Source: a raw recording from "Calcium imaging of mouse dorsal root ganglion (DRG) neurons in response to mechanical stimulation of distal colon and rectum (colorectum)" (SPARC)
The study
The authors remove mouse colorectum with its spinal nerves and dorsal root ganglia (DRG, T12 to S1) still attached, keep them in 32–34°C Krebs solution, and image sensory neurons while the colorectum is stimulated mechanically (distension, mucosal shear) and then chemically. The aim is to characterise colorectal afferents and map where they lie in the ganglia.

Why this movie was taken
It is one recording of many, not chosen for what it shows, and may be uneventful. It films the L6 ganglion of mouse 20200910 (saline group) during graded colorectal distension (15 to 60 mmHg, read from the file name). VGLUT2 neurons express GCaMP6f (brighter when calcium rises); only a small share of a ganglion's neurons serve the colon. Left: widefield fluorescence, reduced in size. Right: same field, aligned, each spot's rise over baseline relative to its surroundings (black none, white 8%), lightly smoothed; it hides field-wide changes, and focus shifts, movement or debris can light it up; rings or crescents are probably dust. 175 frames, one kept in 7 of 1225, so brief events can be missed. No time stamps, stimulus onset times or reliable scale; complete recordings of this series last about 30–35 s. 'Lyr1' is unexplained.

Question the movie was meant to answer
Do any neurons in this ganglion change calcium during colorectal distension, and if so, where and when?

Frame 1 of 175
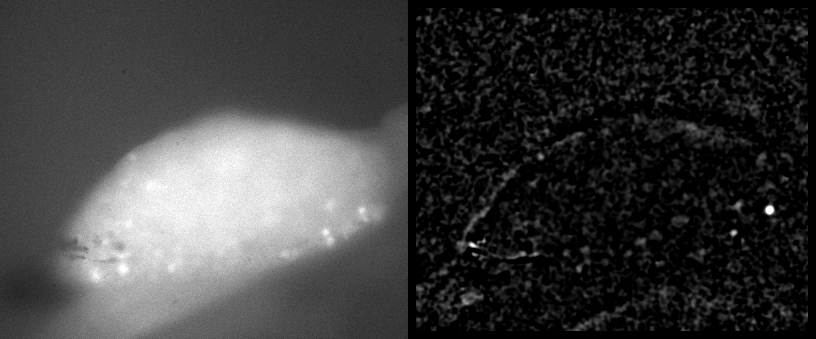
The L6 dorsal root ganglion houses the cell bodies of sensory neurons, each with one axon branch running to peripheral tissue and another into the spinal cord. Only a small share innervate the colorectum. When distension stretches the gut wall, mechanically gated channels in their endings depolarise the membrane and trigger spikes. Spikes that reach the soma open voltage-gated calcium channels; GCaMP6f then brightens and, in colorectal DRG somata recorded in this kind of preparation, usually returns to baseline within 1-2 s (PMC6513768). Raising pressure from 15 to 60 mmHg should therefore separate low-threshold afferents from those needing noxious stretch.

The VGLUT2 neurons already give the whole ganglion a resting glow, with individual somata standing out mainly along its lower margin; this brightness could reflect GCaMP expression, depth or calcium. One soma near the right end is already well above its baseline, and a neighbour in the same cluster is weakly raised. With no stimulus timing, that could be ongoing firing, calcium left from earlier activity, or an early response to pressure. A slow decline in resting fluorescence could also make the first frame look high. The signal tracing the ganglion's edge and the dark strands at its left end probably reflects slight tissue displacement, not neuronal calcium.

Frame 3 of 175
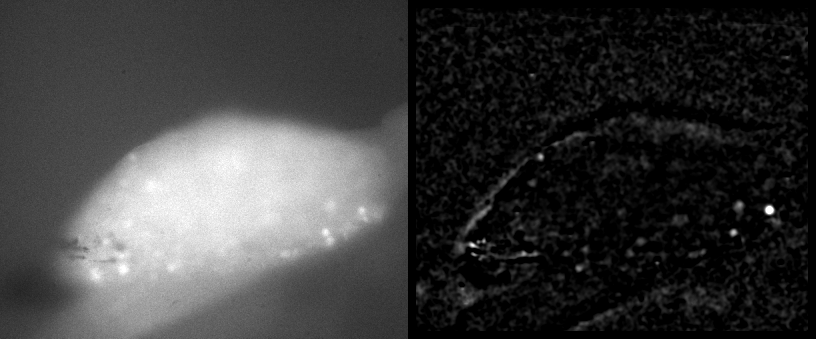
The active soma at the ganglion's right end holds its calcium signal, with no visible onset or recovery; its fluorescence is level and the ganglion does not move. If this is a complete 30-35 s recording, the interval lasts roughly 0.4 s. In DRG somata GCaMP6f usually needs 1-2 s to return to baseline (PMC6513768), so a level signal over so short a time fits continued firing or slow clearance of a large calcium load, but cannot decide between them.

Two neighbours stay weakly raised, the upper one now easier to recognise as a rounded cell. A small soma-like spot on the upper left margin also persists. Because the background flicker has dropped, these cells may simply be clearer, not newly recruited. The marginal spot sits on the ganglion's edge, whose continuous outline still suggests slight displacement, so it is a weaker candidate. Nothing here yet ties any cell to colorectal stretch.

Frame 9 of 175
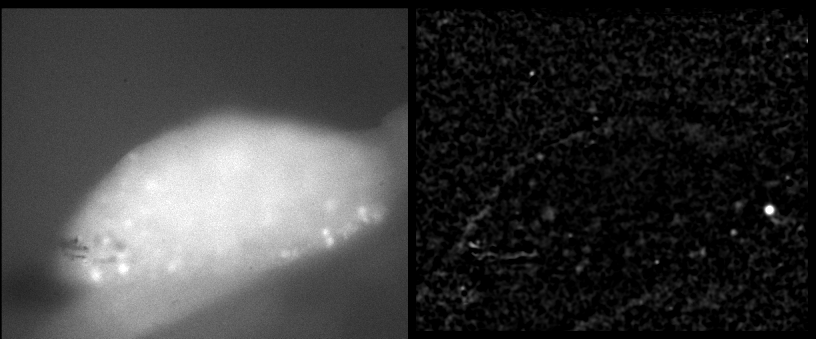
The colorectum has very probably just received its first pressure step. The ganglion begins to shift about 0.5 s before the end of the interval, as the blank strip along the top shows. Two other distension recordings of this ganglion begin to shift at the same frame and an L5 ganglion from another mouse moves slightly soon after, whereas an L6 ganglion under mucosal shear shows no such jump. Pull from the filling colon through the attached nerve probably causes it.

As the ganglion moves, its edge signal, the marginal spot and both weakly raised neighbours fade together, so position or focus produced much of those weak signals. The strongly active right-end soma stays bright for this second, but its fluorescence begins to fall with the shift. Its calcium was high before the step, so this stretch did not start it.

A soma-sized patch in the left half, above and to the right of the left-end somata, brightens by about 1-2% of its surroundings. Most of that rise comes while the ganglion is still in place, roughly half a second before the shift. This favours a deeper neuron firing a few spikes, and the timing argues that it was not triggered by the stretch. A later refocus may add to it.

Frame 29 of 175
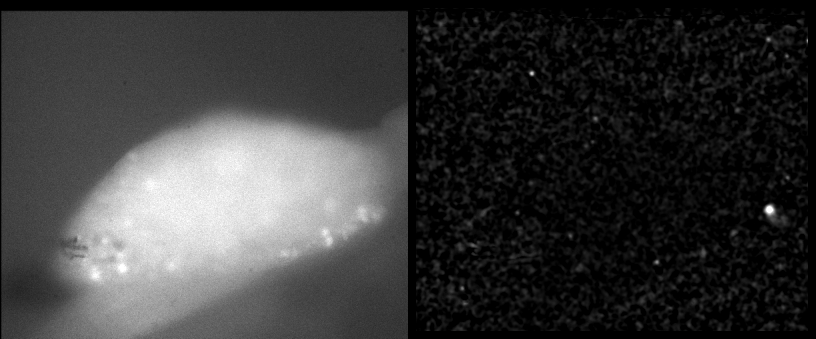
The first distension step is probably being held: the ganglion settles over the first half-second or so and then stays in its new position for roughly 3 s, if this is a full 30-35 s recording. No neuron is convincingly recruited by it.

The right-end neuron is already losing its signal slowly. It still looks fully raised on the change map, which is saturated there, but its fluorescence falls a little through the interval, even after the ganglion has settled. Slow clearance of a large calcium load or tapering firing would fit, though slight defocus could contribute.

The left-half patch fades over about the first second. The ganglion's edge signal also weakens then, but the patch keeps fading after the ganglion has come to rest, and about a second is what GCaMP6f recovery after a few spikes would give. In two other recordings of this ganglion, a cell at nearly the same spot flashes repeatedly, which supports a real neuron here.

A patch just below and to the right of the active soma has been lit since the ganglion took up this position and wavers at about the same level to the end. It overlies a soma already bright at rest, so displacement explains it better than a second neuron starting to fire.

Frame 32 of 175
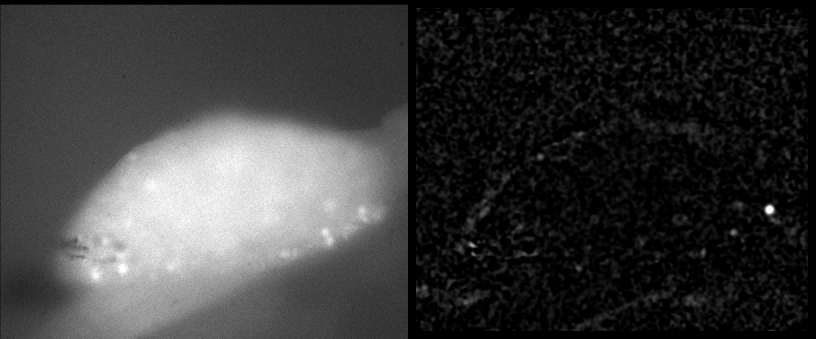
The first pressure step has probably just been released. The ganglion moves most of the way back to its starting position at the end of the interval, about 4-5 s after the first shift if this is a full 30-35 s recording. That is close to the 5 s steps used in earlier work with this kind of preparation (PMC6513768), and two other recordings of this ganglion move back at the same frame.

The shift brings back the ganglion's outline, the marginal spot and faint signals from both neighbours in the right-end cluster. Their joint return at the starting position supports position, not recruitment by stretch. The patch below and to the right of the active soma, present throughout the hold, weakens and narrows to a streak as the ganglion leaves that position, so it needs no second neuron either.

The first soma stays bright through the displacement, so movement alone explains its signal poorly. No other neuron shows a clear response as the stretch ends.

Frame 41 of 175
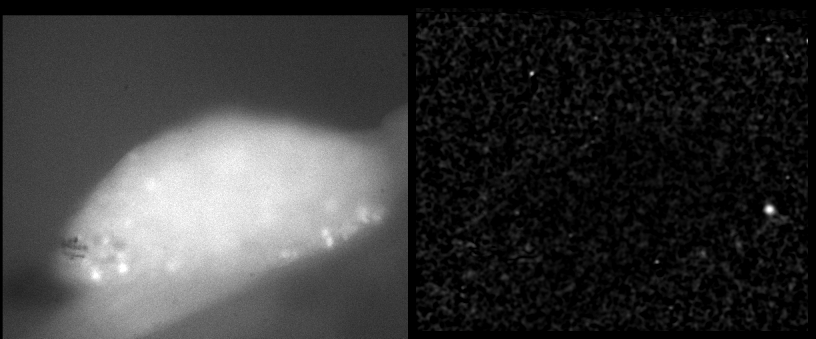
The neuron at the ganglion's right end is losing calcium slowly, and no other cell convincingly joins it. The ganglion rests near its starting position for most of the interval, which allows a fair comparison with the first frames: the soma now stands about 25% above its surroundings instead of 33%. A bright neighbour in the same cluster loses only a little over the same time, so general fading or focus explains a small part. The change map is saturated over this soma and hides most of the decline.

The second pressure step then probably begins. The ganglion jumps within about 0.4 s, farther than in the first step, and two other recordings of this ganglion jump at the same frames. The active soma's bright core shrinks with the jump, probably part defocus, part continuing decline. Both neighbours vanish together with the outline and the marginal spot, which further supports position over recruitment.

Only a faint streak remains beside the active soma. The sharp specks appearing outside the tissue are probably dust.

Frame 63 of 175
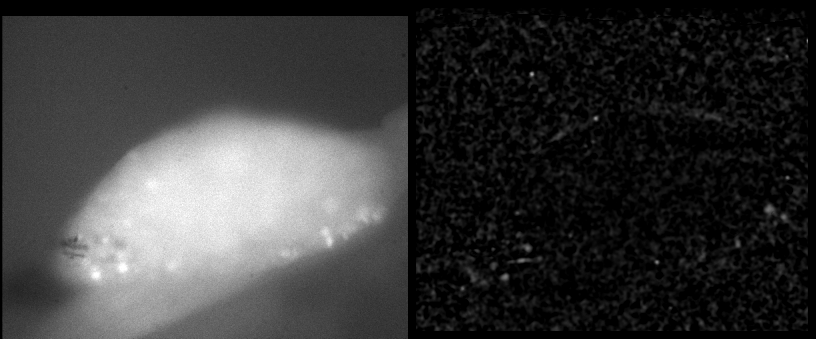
The active neuron at the ganglion's right end continues to lose its raised calcium while the second pressure step is probably held. The ganglion stays in one position for roughly 4 s, if this is a full 30-35 s recording, yet the soma's rise over baseline more than halves, so a shift explains the decline poorly, though slow defocus could contribute. The fall looks steeper than before partly because the change map is no longer saturated. By the end the soma still stands about 10% above its surroundings, so a moderate signal remains. The fade takes seconds, slower than the 1-2 s in which GCaMP6f usually recovers in DRG somata (PMC6513768). Firing may be tapering off, or the soma clears a large calcium load slowly. Because the decline began before this step and runs smoothly through it, stretch neither started nor visibly restored it.

Its lower-right neighbour stays faintly raised without a clear transient. Weak spots and a streak among the left-end somata hold with the larger displacement and are likelier due to position than recruitment. No neuron shows the rise and fall expected of a responding afferent.

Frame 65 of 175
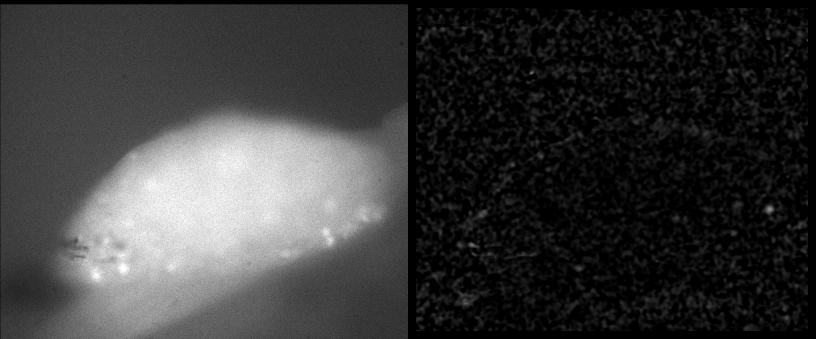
The second pressure step has probably just been released: the ganglion returns close to its starting position within about 0.2 s, after a hold about as long as the first. Two other recordings of this ganglion return at the same frame. No neuron visibly answers the release.

The active neuron at the right end has not fully recovered. It keeps a moderate calcium signal, slightly more compact after the shift, a change too small and too close to the movement to call renewed firing. Because the signal stays far below its level when the ganglion last rested here, defocus at one position is a less likely cause of the slow fade, and a genuine fall in calcium becomes more convincing. The residue could be slow clearance or low-rate firing; neither follows the stretch.

Its lower-right neighbour disappears with the shift, so its faint rise was probably positional. The weak left-end spots also fade, while a thin outline appears along the ganglion's left margin; displacement explains this exchange better than neurons switching on and off. No new cell is convincingly recruited.

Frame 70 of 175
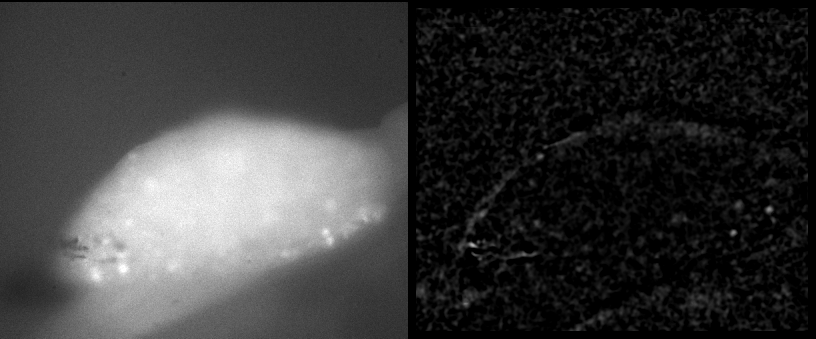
The formerly active neuron at the right end keeps a falling residual calcium signal while the ganglion rests between pressure steps for roughly another second, if this is a full 30-35 s recording. Compared with the previous rest at the same position, its contrast with its surroundings has dropped from about 25% to 12%, whereas a bright neighbour in the same cluster has lost only a few per cent of its own. This makes a real calcium decline much likelier than a change in focus. A small rise as the ganglion resettles is followed by further fading; it looks like the same decline continuing, not renewed firing.

A soma on the lower margin, to the left of that neuron, brightens within about 0.2 s and then holds as a compact spot, with a weaker neighbour above it. Both somata already glow at rest, and both were lit in the same way whenever the ganglion lay in this position before, together with its outline. Position therefore explains them better than recruitment by the end of stretch.

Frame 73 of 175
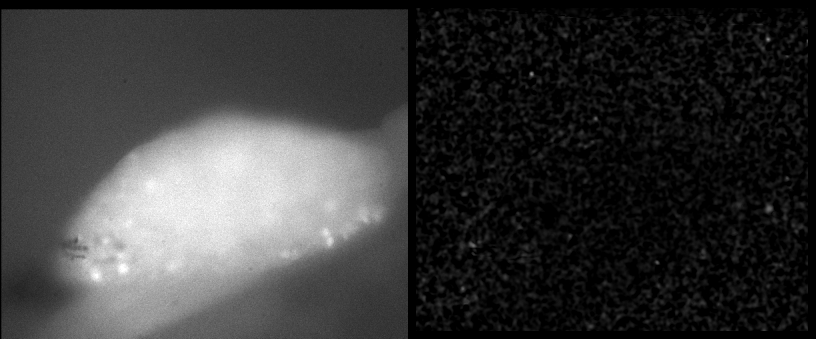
The third pressure step is probably starting. The ganglion rests until the last moment, then begins to shift within about 0.2 s if this is a full 30-35 s recording, and two other recordings of this ganglion start to shift at the same frame. The interval between the starts of successive shifts has been regular, as a timed stimulus would give.

The lower-margin soma and its weaker upper neighbour are not afferents responding to this stretch: they hold their signal while the ganglion stays put and lose it as the ganglion moves and its outline disappears. Calcium clearance from two DRG somata would probably not finish so abruptly and together, although a coincident brief transient cannot be ruled out.

The formerly active neuron at the right end behaves differently. It keeps its residual signal through this first movement, only a little dimmer, so displacement alone explains the residue poorly. Slow clearance, low-rate firing or an imperfect baseline all remain possible. No new neuron is convincingly recruited.

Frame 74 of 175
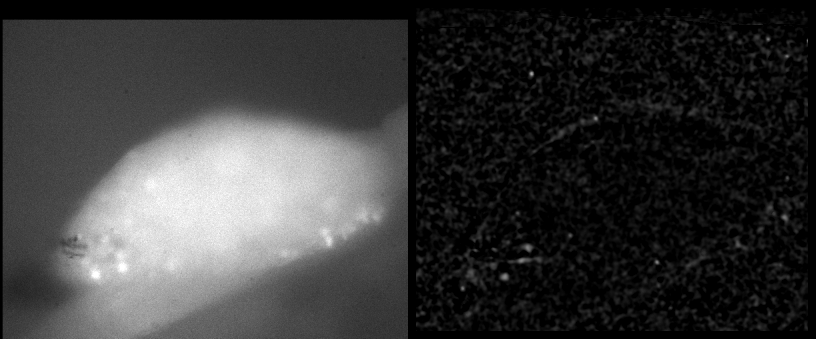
The third pressure step probably reaches its hold here. Within about 0.2 s, if this is a full 30-35 s recording, the ganglion moves to a position farther from its start than in either earlier step, and this displacement probably accounts for nearly everything that lights up. Among the left-end somata, two compact spots and a flat streak appear together, just as the ganglion's upper outline returns and a wider blank strip opens along the top. The streak lies along the upper border of a soma that is already bright at rest, as expected when a bright cell is slightly misaligned, whereas a calcium rise should fill the cell body. The lowest spot is rounder and coincides with another bright resting soma. The same left-end sites were lit more weakly during the smaller displacements, so the signal grows with displacement. A graded stretch response would grow too, but would not be expected to outline cell borders.

The formerly active right-end neuron barely stands out on the change map, although its fluorescence hardly alters, so the last dimming mostly reflects the shift. A faint spot beside it is the neighbour that appears whenever the ganglion is displaced.

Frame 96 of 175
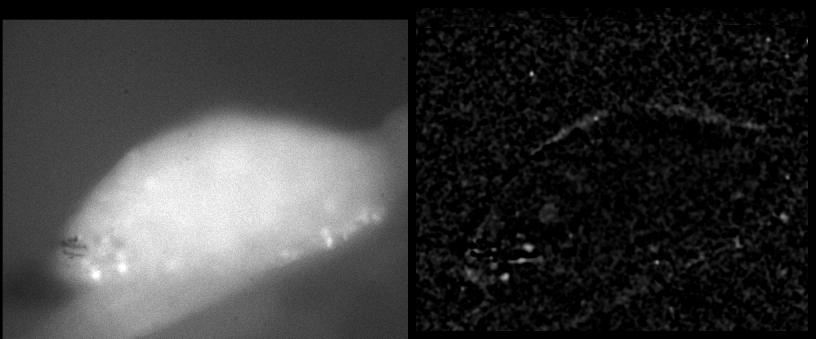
A neuron in the left half of the ganglion, above and to the right of the left-end somata, probably fires a short burst here. A soma-sized, evenly filled round patch is absent at first, grows over a little more than a second (if this is a full 30-35 s recording), peaks, then dims to a little over half by the end. The ganglion stays in its displaced position, and its outline and left-end streak are lit well before the patch rises and remain lit as it fades. Displacement therefore explains it poorly, though a local focus change is possible. No bright resting soma marks the spot, so the cell is probably dim or deeper.

The same spot brightened briefly near the start of the recording, just before the first shift, and stayed quiet through the second step. The present rise begins about 2 s into the probable third step, not at its onset. A stretch-sensitive afferent with a threshold between these pressures could respond late, but activity before any step and silence in the second make irregular spontaneous firing likelier.

The left-end spots and streak hold with the position for about 4 s, supporting displacement over calcium. The formerly active right-end neuron fades further without a renewed rise.

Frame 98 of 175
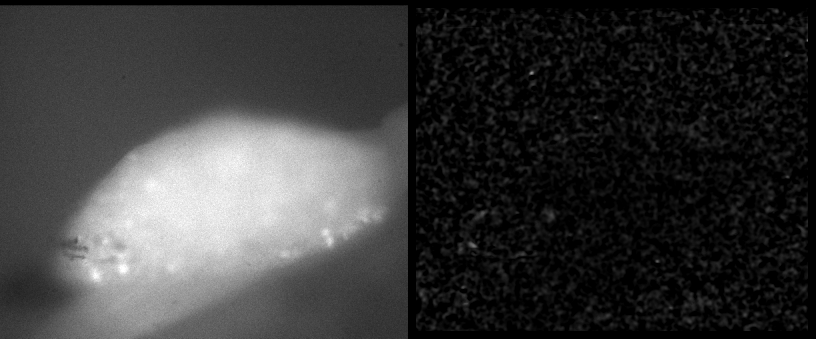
The third pressure step is probably being released: the ganglion moves back toward its starting position over roughly 0.4 s, if this is a full 30-35 s recording, and two other recordings of this ganglion do so at the same frames. Its outline and the left-end spots and streak weaken, then almost vanish as the blank strip along the top narrows, as expected if position produced them.

The left-half neuron keeps its calcium signal through this move. The soma-sized patch had been dimming, but now stays nearly level, at a little over half its peak. Because it outlasts the outline and spots, displacement explains it poorly and a calcium transient looks more likely. The pause in its fade could mean another spike or two, or a small refocusing gain during the shift.

New faint marks near the ganglion's left margin probably reflect its new position. The small right-end spot also fades, so no activity can be read from it. No new neuron is convincingly recruited by the end of the stretch.

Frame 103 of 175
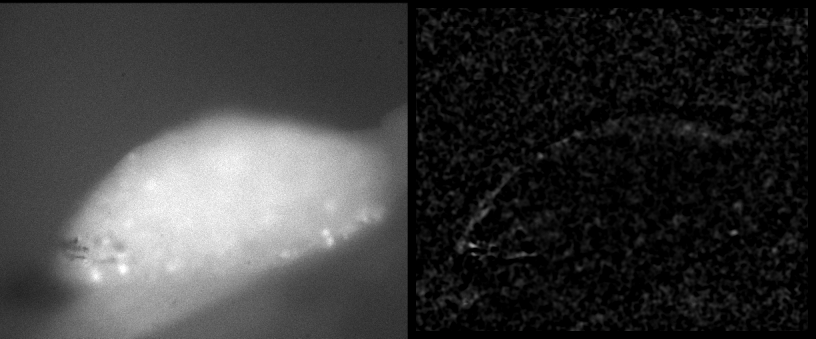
The left-half neuron is clearing its calcium slowly. Its rounded patch weakens over about a second, if this is a full 30-35 s recording, and is only a little above the flicker by the end. The decline runs on while the ganglion rests near its starting position between pressure steps, so it does not follow the earlier jump. About a second is what GCaMP6f recovery after a few spikes would give in DRG somata (PMC6513768).

The ganglion drifts slightly as it settles, and its left and upper margins light up as a continuous outline over about half a second, with the left-end streak strengthening alongside. Brighter knots within the upper margin grow with that outline and are better explained by displacement than by newly active neurons.

In the right-end cluster, a soma on the lower margin, already bright at rest, gains a small compact signal, which then weakens slightly; a neighbour above it is faintly raised. The same pair has lit up in each earlier rest at this position, so position again seems likelier than firing. No neuron is convincingly recruited.

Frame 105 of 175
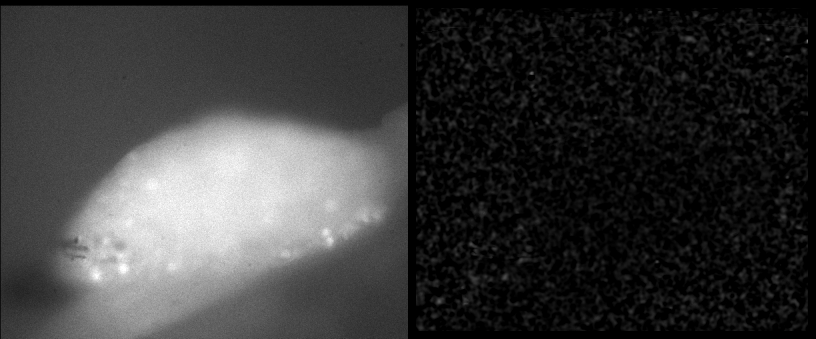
The fourth pressure step is probably starting. The left and upper outline dims slightly at first, then vanishes within about 0.2 s, if this is a full 30-35 s recording, as the ganglion begins to shift and the blank strip along the top widens; two other recordings of this ganglion start to move at the same frame. The knots in the upper margin disappear with it, and the left-end streak falls to a trace, supporting displacement as their source.

The lower-margin soma in the right-end cluster weakens slightly and then loses its signal in the same step, as does its faint upper neighbour. Calcium clearance could have contributed to the first dimming, but the shared, abrupt ending again favours position.

With the movement signal nearly gone for a moment, no neuron holds a clear calcium signal above its surroundings. The left-half neuron fades into the flicker, and the formerly active right-end neuron no longer stands out, consistent with both having returned near baseline. Small residual rises could still be lost in the flicker, and nothing here shows recruitment by stretch.

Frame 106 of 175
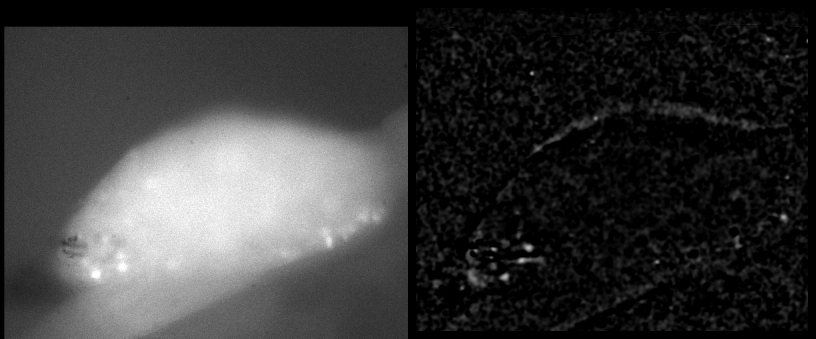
The fourth and strongest pressure step probably arrives here. The ganglion is displaced within about 0.2 s, if this is a full 30-35 s recording, farther than in any earlier step, and the four displacements have grown in order, as 15 to 60 mmHg steps would be expected to make them. Two other recordings of this ganglion jump at the same frame.

The movement probably explains nearly all of the new signal. The blank strip along the top widens sharply as the upper outline returns and the left-end somata regain their spots and flat streak, the same set as in the third step. Such a repeatable, simultaneous pattern fits position better than recruitment by stretch.

The tissue also seems to tilt, blur or change focus: two bright somata on the lower margin merge into one vertical smear, a soma right of the left-end group dims, and the dark strands change shape. Partial uncovering by those strands could brighten nearby cells.

A small spot also appears in the right-end cluster, over a soma already bright at rest and lit in every displaced position. The left-half neuron shows no renewed calcium rise at this onset.

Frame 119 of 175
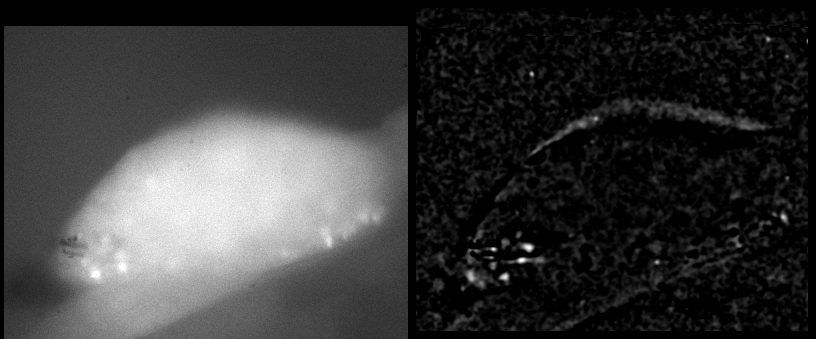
No neuron is convincingly recruited while the ganglion holds its displaced position for roughly 2.5 s, if this is a full 30-35 s recording, probably under the highest pressure. The left-end somata keep the same spots and flat streak. These strengthen slightly at first, together with the ganglion's upper outline, then stay nearly level. After a short burst of spikes, GCaMP6f would be expected to fade over this time. Sustained firing could maintain such a plateau, but several cells rising and holding in step with the tissue edge fits position better.

The small right-end spot also persists without a clear fade; a held offset of a bright soma, or less probably continued firing, would explain it. The lower margin becomes a clearer line by the end, with dark gaps around the somata there, suggesting a little further drift or tilt.

The left-half neuron shows no clear renewed calcium rise, though it fired during the third step; a stretch-driven cell would be expected to answer a stronger step at least as well. The formerly active right-end neuron stays near baseline. A real response that follows displacement exactly could still be hidden among the positional signals.

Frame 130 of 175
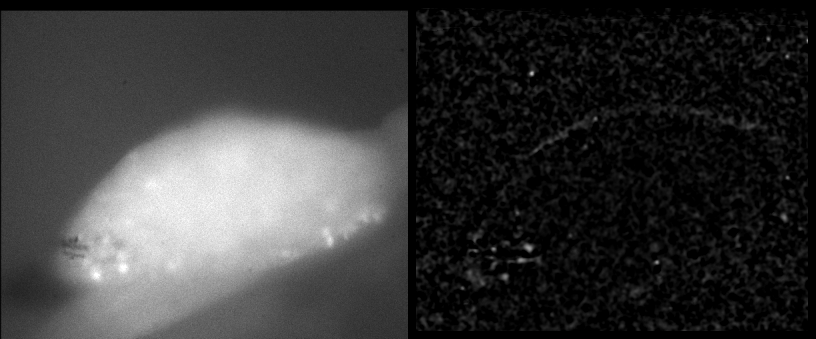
The fourth pressure step has probably just been released, and the left-end somata lose most of their apparent calcium signal as the ganglion moves back. Tissue position, rather than a sustained response to colorectal stretch, therefore probably maintained it. Their spots and flat streak stay nearly level for about 1.7 s, if this is a full 30-35 s recording, so the whole plateau lasted 4-5 s, the same as each earlier displacement. They then dim together within about 0.4 s, along with the upper outline and the small right-end spot, as the blank strip along the top narrows. Neurons clearing separate calcium loads would be unlikely to hold and fall in such step with the tissue edge.

The tissue also refocuses: the lower-margin smear separates again into distinct somata, and the soma right of the left-end group reappears. Faint remnants at the left end keep the same arrangement, as a smaller offset would leave.

The left-half neuron brightens faintly about 3 s into the step and fades within half a second, too close to the flicker to call firing. No other cell is convincingly recruited.

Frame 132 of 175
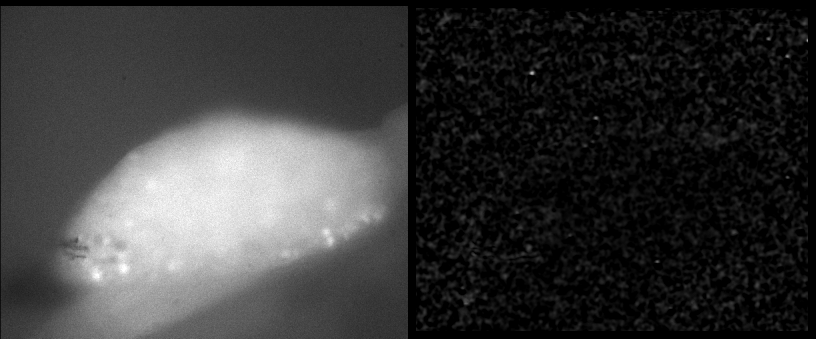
The ganglion settles back towards its usual position after the last probable pressure step, and the left-end somata lose what remained of their apparent calcium signal. The upper outline and small right-end spot vanish within about 0.2 s, if this is a full 30-35 s recording, as the blank strip along the top narrows further. The left-end spots and flat streak dim sharply in that step and are only traces after the next. Calcium clearance could give a short tail like this, but the streak fades alongside the spots, and small, bright somata should reveal a slight residual offset more readily than the ganglion's soft edge does. Position therefore remains the better explanation.

The left-half neuron may be starting to brighten again at the very end: a faint patch at its site rises just as the other signals fade. With one frame, and the ganglion still settling, this could be a calcium rise or slight refocusing. The formerly active right-end neuron shows no renewed rise, and no cell gives a clear response to the release.

